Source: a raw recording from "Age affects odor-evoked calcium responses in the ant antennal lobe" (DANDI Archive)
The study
The authors image the antennal lobe of living clonal raider ants (Ooceraea biroi) given general odorants or alarm pheromones, and ask whether odour coding differs between young, nurse-like ants (about two weeks) and older, forager-like ants (about two months).

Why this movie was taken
It is one of many trials across odours, concentrations and ages, not chosen for what it shows. A 60-day-old worker (clonal line B; ie1-DsRed, ObirOrco-QF2, 15xQUAS-GCaMP6s) receives 48% propionic acid, a general odorant, triggered from 2.4 to 7.4 s. GCaMP6s reports calcium in Orco-positive olfactory sensory axons in the glomeruli. Right antennal lobe; up is lateral, right is anterior, though the picture may be rotated or mirrored. Two-photon; 40 volumes 1.21 s apart, 0 to 47.18 s; 0.385 µm per pixel. Top row: mean of 4 planes 25-70 µm deep; bottom row: mean of 4 planes 85-130 µm deep; other depths are missed. Left: fluorescence, fixed contrast set separately for each row. Right: dF/F against the first 3 volumes (dark grey no change, brighter a rise, black a fall), smoothed. Planes are aligned in x and y only; depth movement can cause flicker or mottling, and bleaching slow dimming.

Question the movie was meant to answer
Does calcium in the antennal lobe change around the propionic acid stimulus, and if so where, when and for how long?

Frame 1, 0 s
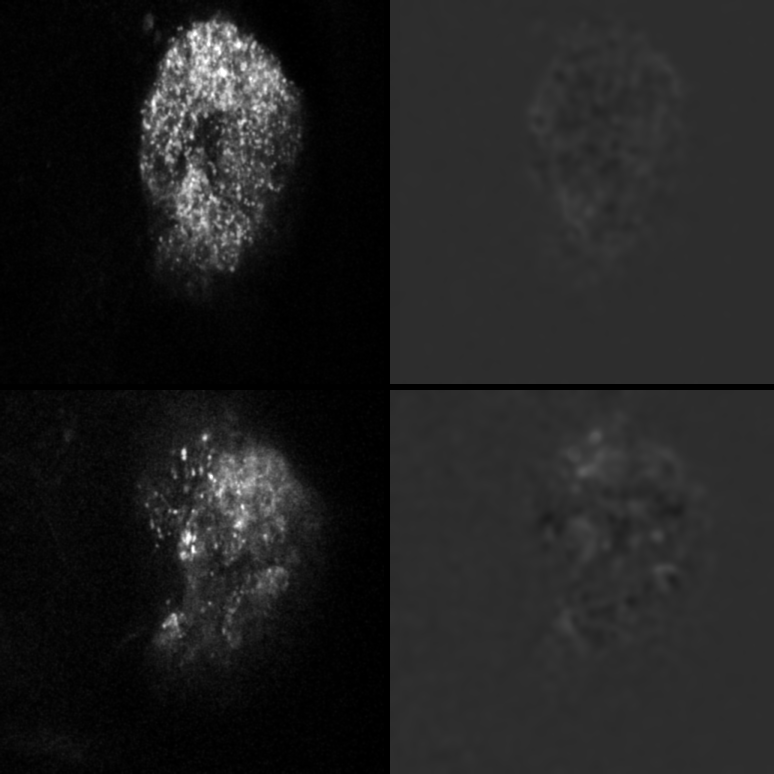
The antennal lobe is the ant's first odour-processing centre. Sensory neurons in the antenna send axons here, and in insects generally, those sharing an odorant receptor converge on one glomerulus, where they synapse onto projection neurons and local interneurons. Spikes reaching the terminals open calcium channels, so GCaMP6s reports sensory input to the lobe rather than its output. An odour should therefore raise calcium in the glomeruli whose receptors it activates. The trial asks which Orco-positive axons answer concentrated propionic acid. In flies, many acids are sensed largely through ionotropic receptors that do not require Orco; if ants do the same, that part of the response would be invisible here.

The lobe is now at rest, about 2.4 s before the trigger. In the shallower planes, labelled axons pack the neuropil with fine puncta, probably terminals and varicosities, around a dim core that holds little labelled axon. Deeper, the label is patchier, with scattered bright spots beside broader, diffuse glomerular territories. No glomerulus stands out as active: dF/F is nearly flat in the shallower planes and only faintly mottled in the deeper ones. Because this volume belongs to the baseline, that mottling could be small depth shifts or weak spontaneous activity.

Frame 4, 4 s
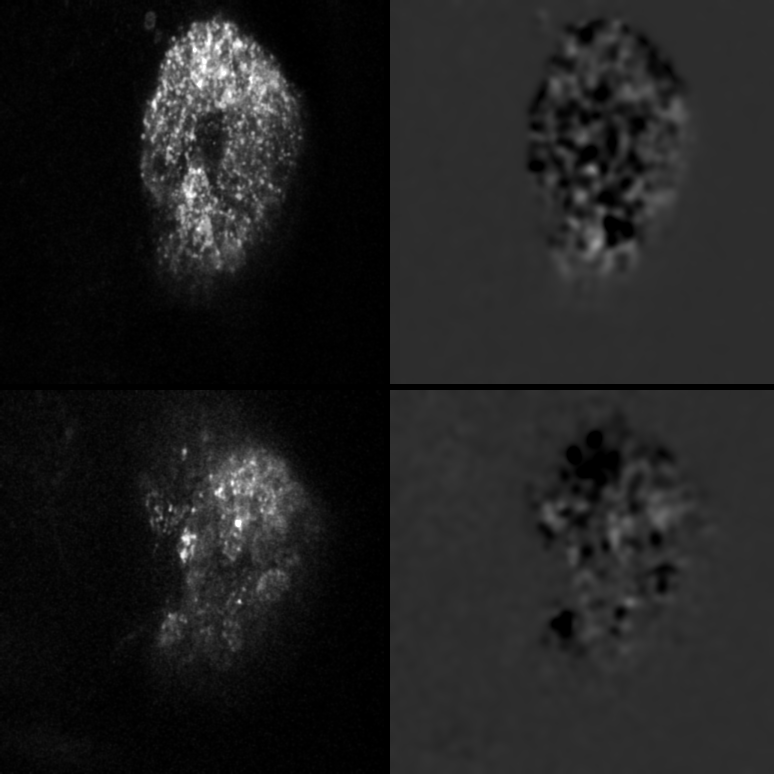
The antennal lobe has probably moved in depth just after the trigger, and this movement hides any early odour response. Structure changes along with signal. The shallower neuropil's unlabelled core widens, the fine terminals around it form a new pattern, and a cluster of bright puncta at the lateral edge of the deeper planes almost disappears while rounded glomerular outlines become clearer nearby. Calcium entry would brighten existing terminals, not replace them, so the finely mixed rises and falls in dF/F mostly reflect different axons entering and leaving the imaged planes.

The deep puncta had already begun to fade at 2.4 s, around trigger onset, and the larger shift followed one volume later. The ant may have moved in response to the valve, airflow or acid, or on its own. A small rise toward the medial end of the shallower lobe could include sensory input, but it lies against an equally strong fall. No whole glomerulus is yet convincingly active.

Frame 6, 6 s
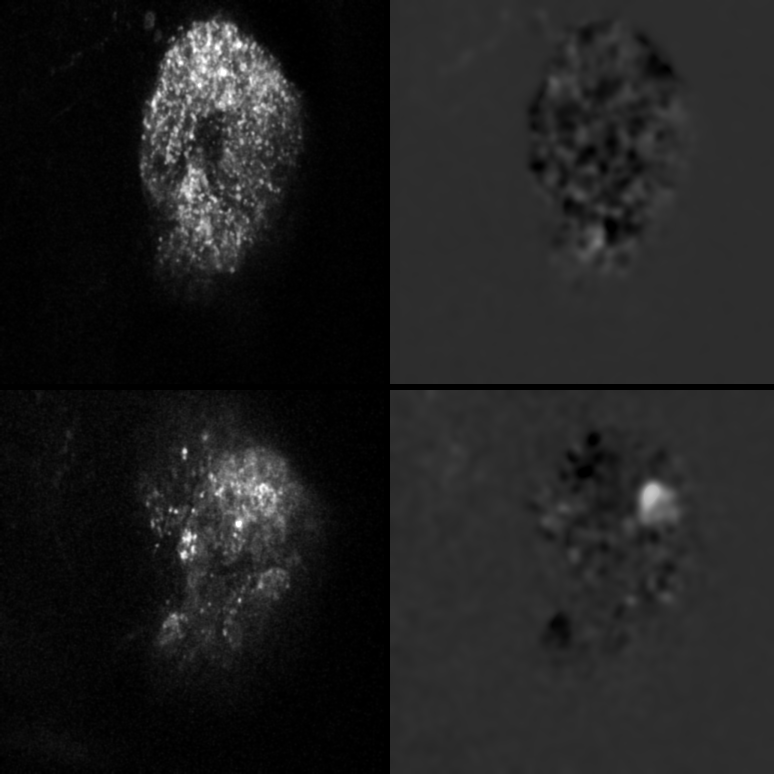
Olfactory sensory axons in one compact territory of the deeper lobe, on its anterior side toward the lateral edge, are now loading with calcium, the first convincing odour response of the trial. The rise builds at a fixed site, from a faint, ambiguous patch at 4 s to a clear one at 5 s and a strong, sharply bounded one at 6 s, and the raw GCaMP6s signal brightens there too. It strengthens while the movement-related rises and falls elsewhere weaken, so drifting tissue is a poor explanation.

The patch has a brighter part beside a dimmer one, perhaps two neighbouring glomeruli or one cut unevenly by the planes. Such confinement fits axons sharing a receptor sensitive to propionic acid. The build-up over seconds probably combines odour delivery, continued firing and slow GCaMP6s kinetics.

The shallower medial rise fades along with its neighbouring fall, supporting movement there; the shallower planes show no comparable response.

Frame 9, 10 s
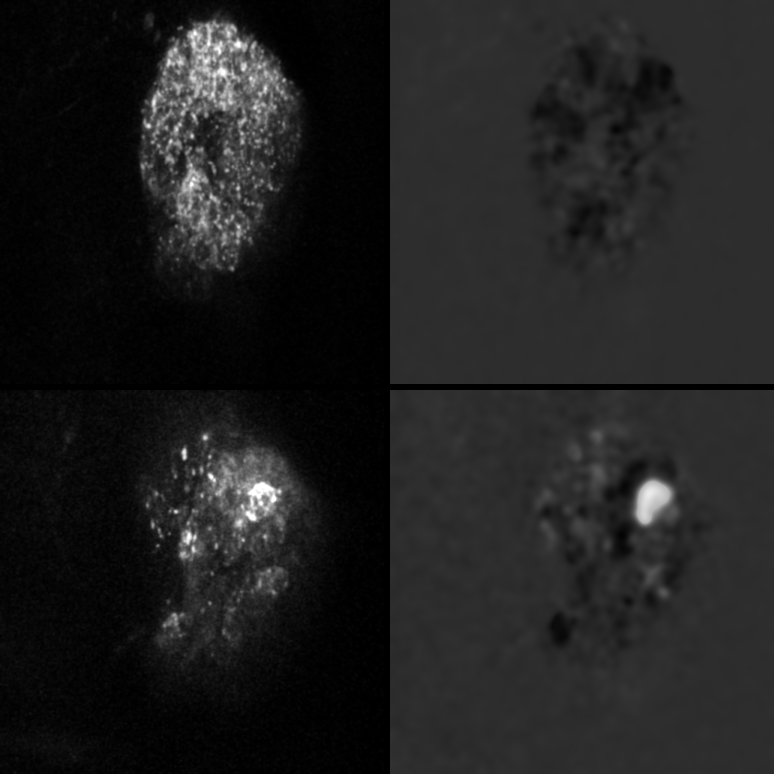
The Orco-positive axons of the deep anterior-lateral glomerulus keep accumulating calcium, and their response is strongest so far at 10 s, at roughly 150% above baseline, more than 2 s after the trigger ended. Raw GCaMP6s now outlines a compact cluster of bright terminals with a dimmer centre. Lingering acid, slow clearance from the antenna and continued receptor firing could all sustain this rise; slow indicator kinetics probably add to it. The dimmer anterior-medial flank, which rose by about a third at 5-7 s, is already fading while the main patch grows. One glomerulus dominates, and the flank may be a neighbour with a weaker, briefer response, although its rise began during the first depth shift.

The lobe shifts again at 7 s, when the mottling strengthens in both depth ranges and the shallow medial rise and fall return together. By 10 s that pair has gone and the lateral puncta have reappeared, so the lobe is nearer its starting depth. The response persists through both positions, although the return may exaggerate its latest growth. A faint dark rim beside it could reflect inhibition of neighbouring axons, but displacement is equally plausible.

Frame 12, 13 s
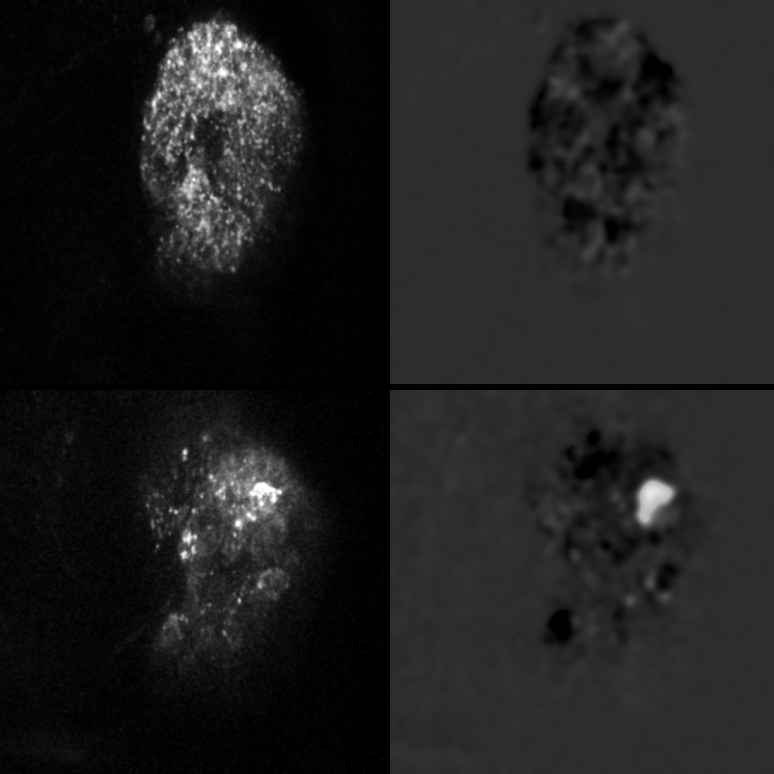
The Orco-positive axons of the deep anterior-lateral glomerulus hold their calcium high, nearly 6 s after the trigger ended. Their rise has levelled off: dF/F stays close to its 10 s strength with no clear decay, whereas the weaker anterior-medial flank has almost returned to baseline. GCaMP6s normally decays within a few seconds after brief firing, so such a plateau suggests continuing receptor drive, probably from lingering acid or slow adaptation; sustained calcium in the terminals is also possible.

In the shallower lobe, a rounded anterior-lateral territory, probably one glomerulus, has dimmed by almost a fifth. The fall grew steadily from 5 s and was already clear at 10-11 s near the starting depth, so movement alone does not explain it; lost baseline calcium or bleaching could.

Meanwhile the lobe drifts in depth again, more gradually than at 4 s. The deep lateral puncta fade step by step from 11 s and the shallower unlabelled core widens. The responding terminals change from a ring to a lateral crescent, probably because the planes now cut the glomerulus differently. Falls at the lateral puncta and in a posterior-medial territory accompany this shift, so they are weak evidence for inhibition. No second glomerulus joins the response.

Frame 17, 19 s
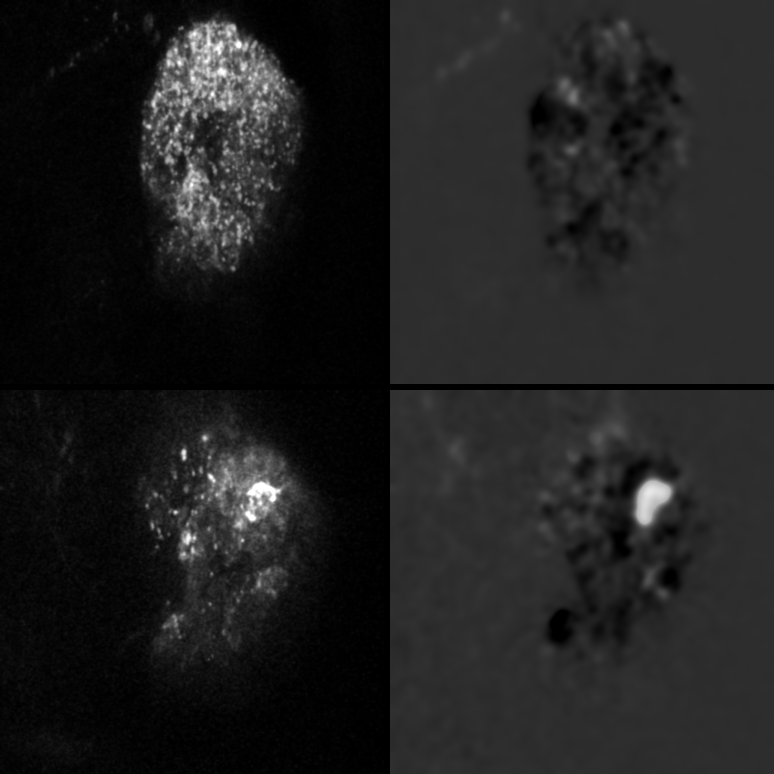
The Orco-positive axons of the deep anterior-lateral glomerulus still hold their calcium high at 19 s, about 12 s after the trigger ended. Their dF/F shows no clear decay from 13 s. Slow GCaMP6s decay alone is unlikely to sustain such a plateau, so lingering acid and continued receptor firing, or persistent calcium in the terminals, remain the better explanations. In flies, intense odour pulses prolong firing in sensory neurons, but presynaptic GABA receptors shorten the response at their terminals (PMC4994068); no such sharpening is evident here. No other glomerulus shows a sustained rise, and the rounded shallow anterior-lateral fall begins to shrink.

The lobe holds its displaced position until 18 s, then shifts abruptly: by 19 s the medial tail of the response regains its strength and the lateral puncta return as their fall weakens. This supports different cuts through one active glomerulus. A thin strand outside the lobe, visible by 16 s, is probably a trachea or sheath brought into the planes by tissue movement. The posterior-medial glomerulus stays dark in dF/F despite the shift, so displacement is not the whole explanation. The same territory also darkened when this ant received the alarm pheromone 4-methyl-3-heptanone, so bleaching or a slow loss of baseline calcium is more plausible than inhibition specific to propionic acid.

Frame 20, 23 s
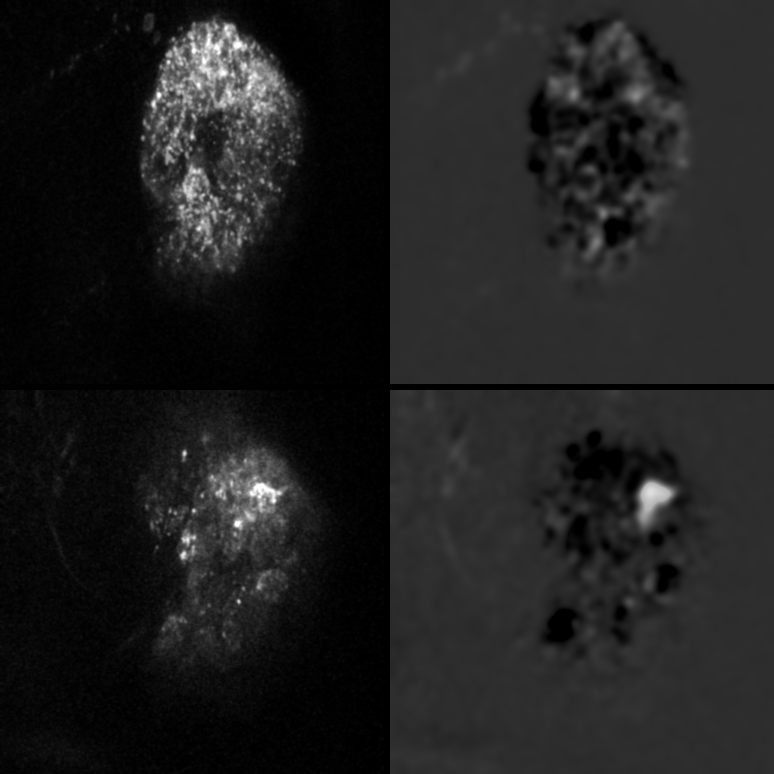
The Orco-positive axons of the deep anterior-lateral glomerulus still hold raised calcium at 23 s, almost 16 s after the trigger ended, and a second territory is changing. Their response is steady through 21 s, while the lobe stays near its starting depth, so the plateau does not depend on one displaced view. Continued receptor drive or slow calcium clearance from the terminals remain the likeliest causes.

The rounded shallow anterior-lateral territory, down by a sixth at 18 s, climbs back to baseline by 22-23 s, and a spot on its posterior-medial side turns brighter than at the start. This reversal began near the starting depth, so it may be calcium rising in another glomerulus, although the spot is partly position-dependent.

The lobe moves in depth again from 22 s. By 23 s the lateral puncta fade, the shallower core widens, and mixed rises and falls spread through both depth ranges. The active ring becomes a crescent and its medial tail narrows, as in the earlier displaced position, so this is more probably a different cut than the start of recovery.

The posterior-medial fall persists at both positions, so bleaching or slowly falling baseline calcium may contribute. Its enlargement during this shift suggests that movement contributes too.

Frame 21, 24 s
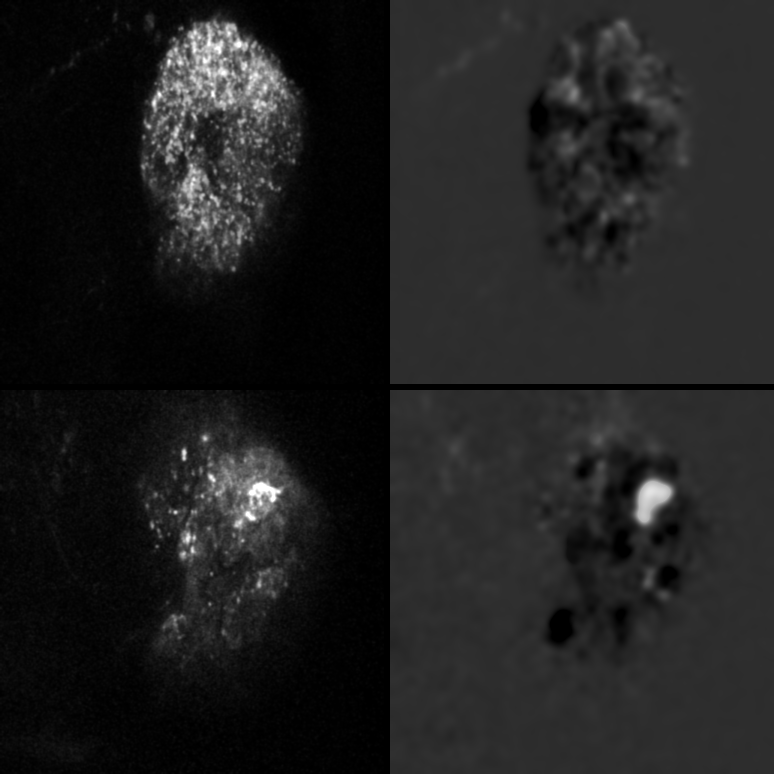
The Orco-positive axons of the deep anterior-lateral glomerulus are still loaded with calcium at 24 s, almost 17 s after the trigger ended, and the lobe has moved most of the way back toward its starting depth. The medial tail of the response regains its width within one volume, and bright terminals reappear along that side in raw GCaMP6s. This supports the earlier reading that the narrowing at 23 s was a different cut through an active glomerulus, not the start of recovery. The lateral puncta partly return as their fall shrinks, and the mottling weakens in the shallower planes. There, the rounded anterior-lateral territory is now slightly brighter than at the start, having been almost a fifth darker at 13-17 s. It keeps climbing whichever way the lobe moves, so a slow rise in calcium in its axons is plausible, though still small.

The posterior-medial fall barely changes while most others weaken, so reduced calcium or bleaching there remains possible, though labelled terminals that have not returned to the planes could also explain it. The smaller anterior-medial fall has a rise along its edge, a pairing that better fits displacement.

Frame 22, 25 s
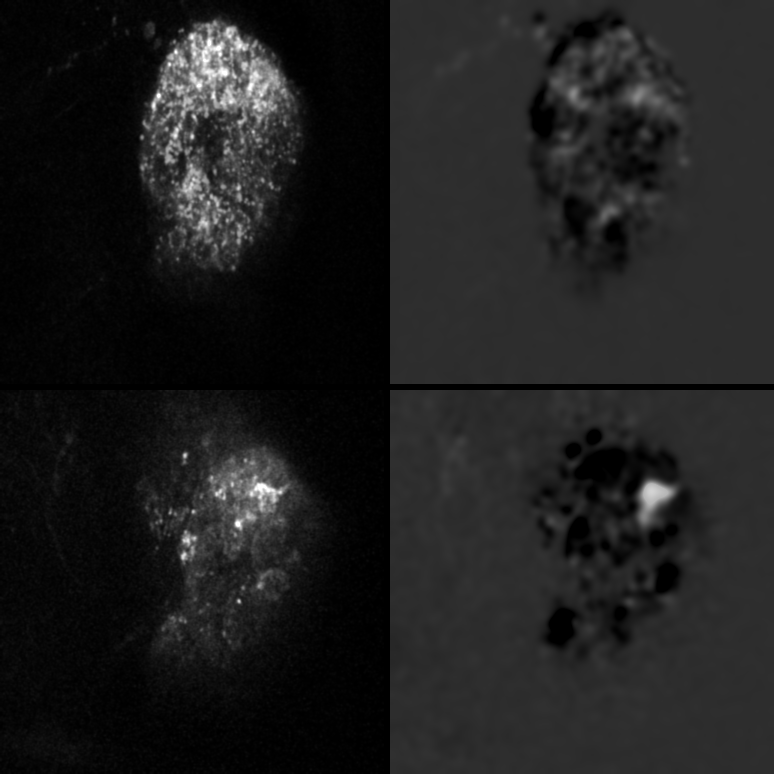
The antennal lobe has moved in depth again, undoing the partial return of the previous volume, while the Orco-positive axons of the deep anterior-lateral glomerulus stay loaded with calcium almost 18 s after the trigger ended. Their response covers a smaller area and its medial tail is weaker, but bright terminals remain along the lateral side in raw GCaMP6s. The same crescent appeared at 23 s and reversed within one volume, so a different cut through the glomerulus explains it better than sudden calcium clearance. A slight decline could be hidden beneath the movement.

The deep lateral puncta fade as the fall there spreads, and the shallower lobe gains a dark lateral rim with mixed rises and falls inside, all fitting displacement. Shifts this frequent suggest that the ant is moving repeatedly, perhaps through muscle contractions or pumping of haemolymph. The shallow anterior-lateral territory edges further above its starting level through this reversal, strongest on its posterior-medial side, as expected if its axons are slowly gaining calcium. The posterior-medial fall persists without separating calcium loss, bleaching and displacement.

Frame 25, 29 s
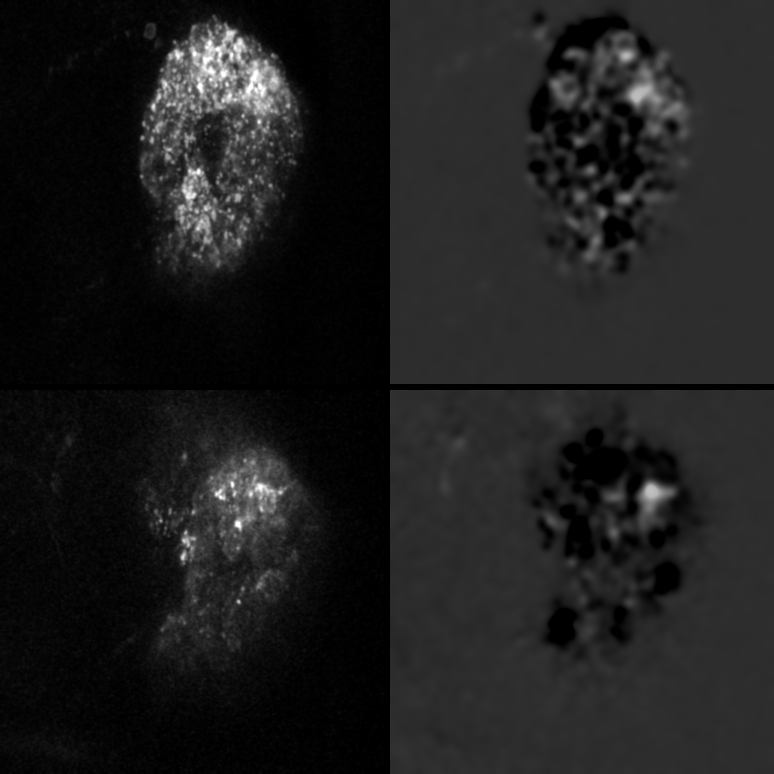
The Orco-positive axons of the deep anterior-lateral glomerulus still hold raised calcium at 29 s, almost 22 s after the trigger ended, but their apparent response has fallen to less than half its strength at 24 s. Most of the drop came by 27 s, together with a large displacement of the lobe; the response recovers slightly at 28 s and weakens again at 29 s. A less favourable cut through the active terminals explains much of it, although real decline could be contributing.

The lobe makes its largest shallow displacement by 27 s and stays there: the unlabelled core widens, and fine, mixed rises and falls fill the neuropil in a pattern that barely changes through 29 s. The shallow anterior-lateral territory now stands clearly brighter than at the start, by over a quarter, with its posterior-medial side up by about three quarters. The shift makes this rise more prominent but did not start it: the territory has been climbing since about 19 s, and earlier shifts toward a similar depth did not brighten the whole territory. Its axons are therefore probably gaining calcium as a second, delayed glomerulus; reach of the deep responder into these planes is less likely. The posterior-medial fall persists, still unresolved between calcium loss, bleaching and displacement.

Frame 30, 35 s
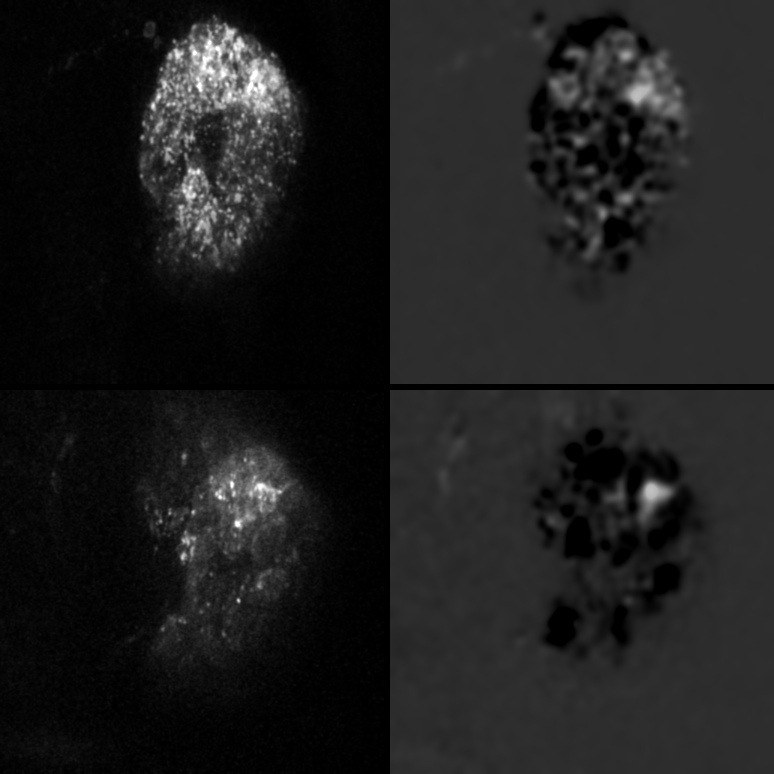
The Orco-positive axons of the deep anterior-lateral glomerulus keep their calcium raised at 35 s, almost 28 s after the trigger ended. The lobe has barely moved since 29 s: the shallow puncta, widened core and mottled dF/F pattern stay nearly fixed, giving the longest steady view of the response so far. In that view dF/F holds at roughly half again above baseline and neither collapses nor shrinks progressively, so the step at 25-27 s was mostly a different cut rather than rapid recovery. Calcium must still be entering these terminals, or clearing from them very slowly; lingering acid around the antenna is a likely cause.

The shallow anterior-lateral rise also levels off, about a third above its starting level, and broadens slightly toward the anterior edge. Its slow climb and later plateau differ from the deep responder's fast rise, which fits a separate glomerulus with a delayed response or a spontaneous change. Falls flanking the deep responder deepen a little by 35 s in this steady view. Bleaching or slowly falling baseline calcium could explain this as well as inhibition, and the posterior-medial fall is unchanged.

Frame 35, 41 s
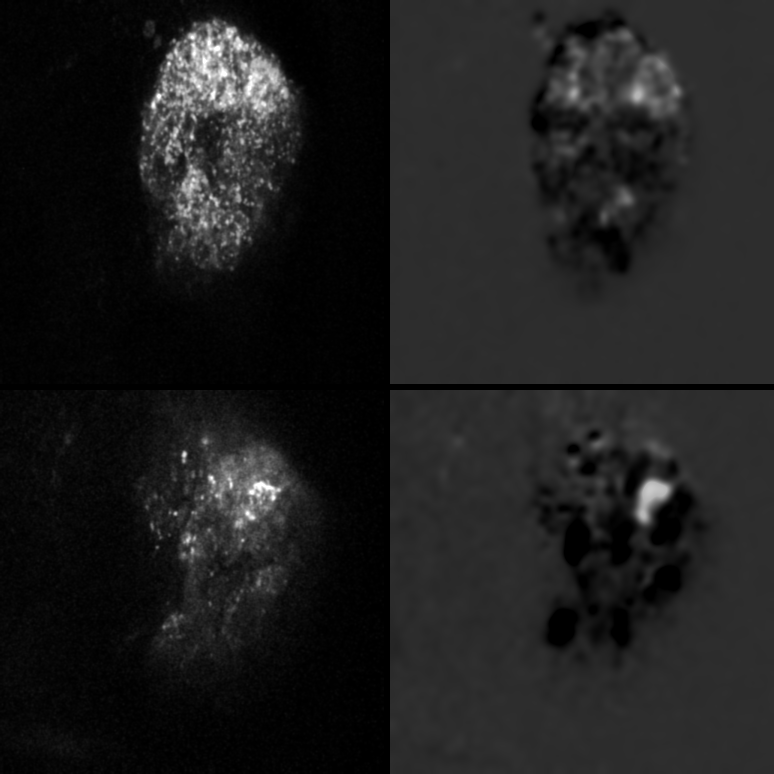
The Orco-positive axons of the deep anterior-lateral glomerulus are still loaded with calcium at 41 s, almost 34 s after the trigger ended, but the response is probably declining. Their dF/F is steady to 36 s, edges up by 38 s, brightens at 39 s, drops back at 40 s and is larger with a broad medial tail at 41 s. The larger swings accompany depth shifts, with the shallow mottling smoothing at 39 and 41 s and returning at 40 s, so the planes are cutting more of the active terminals. Even so, at 41 s the response is only about two thirds of its 19-24 s strength in similar views, which suggests partial recovery beneath the movement.

By 41 s the lateral puncta have partly returned and their fall has shrunk, but the shallow lateral rim stays dark, so the lobe is not fully back. Several compact deep falls, including the posterior-medial one, survive the shift. Their rounded shapes could mark glomeruli with reduced calcium, though bleaching could do the same and residual displacement may contribute. The shallow anterior-lateral rise also persists at about the same strength through these shifts, further evidence for a second glomerulus with raised calcium.

